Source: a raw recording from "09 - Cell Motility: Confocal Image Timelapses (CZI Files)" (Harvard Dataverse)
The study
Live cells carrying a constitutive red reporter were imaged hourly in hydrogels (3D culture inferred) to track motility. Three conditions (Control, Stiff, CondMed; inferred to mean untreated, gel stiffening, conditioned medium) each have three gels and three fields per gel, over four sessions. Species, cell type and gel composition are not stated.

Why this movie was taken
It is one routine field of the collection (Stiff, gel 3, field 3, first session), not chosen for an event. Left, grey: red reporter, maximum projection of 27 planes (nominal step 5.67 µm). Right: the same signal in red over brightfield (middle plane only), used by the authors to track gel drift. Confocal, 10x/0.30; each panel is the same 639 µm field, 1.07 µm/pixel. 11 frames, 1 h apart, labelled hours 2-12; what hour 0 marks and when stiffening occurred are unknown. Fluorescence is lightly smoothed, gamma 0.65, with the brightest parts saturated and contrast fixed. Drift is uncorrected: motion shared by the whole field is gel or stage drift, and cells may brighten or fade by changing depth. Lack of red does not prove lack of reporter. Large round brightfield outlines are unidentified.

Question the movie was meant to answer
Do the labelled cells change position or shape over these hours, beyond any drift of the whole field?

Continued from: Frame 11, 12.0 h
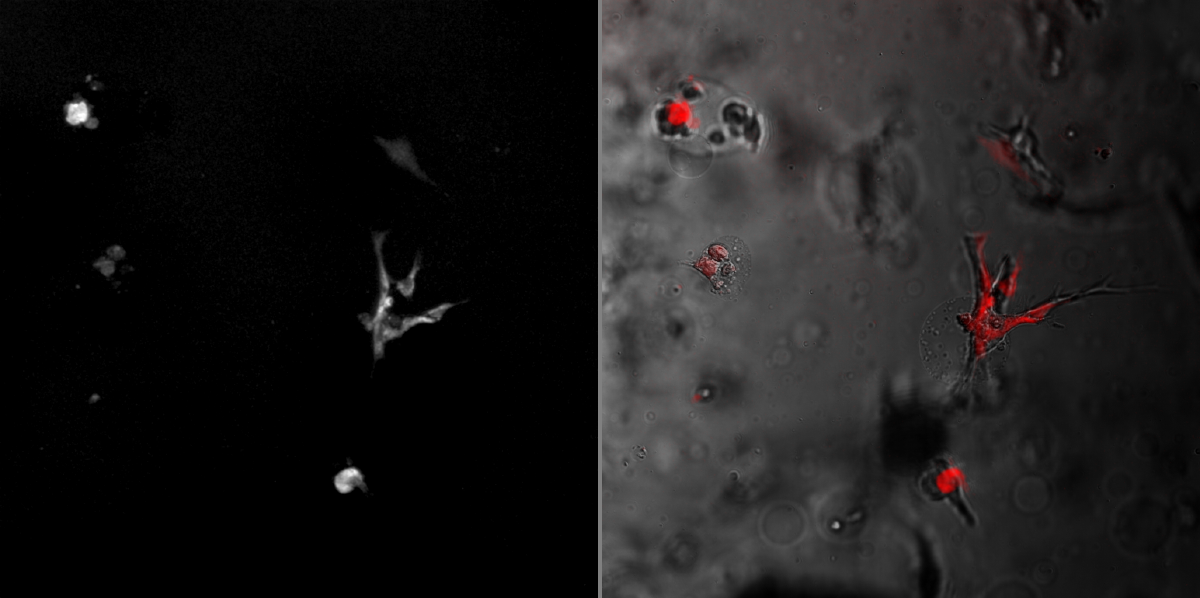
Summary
The labelled cells remodel repeatedly but stay nearly in place. In other 3D cultures, actin growth extends protrusions, adhesions hold them and myosin pulls them back; none of these was labelled here. The branched cell, or cells in contact, first fills its upper arm and grows a spur (hour 3), pauses, then lengthens the arm while the spur shortens (hour 5). At hour 6 the upper and lower arms retract by about 30 and 20 µm, leaving a dark, reporter-bearing knob at the upper arm's old end. The spur regrows over hours 6-7, and the upper arm re-extends at hour 8, withdraws through hour 10, then returns at hour 11, when the knob can no longer be seen separately. At hour 12 the arm's tip merges into a blunt fan and no knob remains. The right-hand arm holds throughout, probably as the most stable anchor. Compared with hour 2, the cell ends with a longer spur and a shorter lower arm. The upper arm's continuous reporter reaches about as far and is fuller, but its brightfield end lies some 15-20 µm short of the knob's first position. Part of the brightening and later fading of the cells is probably an imaging effect, since another field of the same gel follows a similar course. The compact cells round, bulge and become lumpy without spreading, while the dim group hardly changes. No division is evident.

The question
Yes for shape; for position, only slightly. Against unlabelled landmarks, the branched cell's arms change by 10-30 µm within single hours, while its body ends within a few micrometres of its start. Frames 5-8 and 10-12 show this best. Frame 2 mixes the largest shared drift with the spur's growth, and frame 3 shows little real change. The lower compact cell and dim group also stay put; the upper compact cell's bright body shifts about 13-17 µm by hour 12, mostly at hours 5 and 11, without leaving its surrounding outline. The movie answers the question clearly for in-plane shape and partly for movement, because depth is lost in projection and hourly sampling misses quick excursions. With few cells and no control in this field, it cannot attribute this to stiffening.

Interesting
The upper arm leaves a knob behind, tugs it about 5 µm toward the cell at hour 8, and meets its place again at hour 11, after which it is gone. A retraction fibre may have kept this piece tethered so that the cell could regrow along it and take it back. Fairly sure of the return and loss, unsure of the cause; the knob could also have detached or left focus. Label membrane and gel, image every few minutes, and cut the strand with a laser.

The right-hand arm holds while the upper arm and spur alternate. Branched endothelial cells on adhesive networks show such seesaw competition, and having many arms weakens their polarity (PMC12757058); the same could keep this cell in place, as could one strong anchor. Confident in the persistence, speculative on mechanism. Image actin and paxillin with gel-bead displacement, then sever the arm or inhibit myosin.

The upper compact cell's bright body and dim lobe rearrange inside a shared round outline, especially at hours 10-12. This could be cortical blebbing, a loose neighbour, or a dying cell in a cavity. Low confidence. Use nuclear, membrane and viability dyes with fast, higher-resolution imaging, and test whether myosin inhibition stops it.

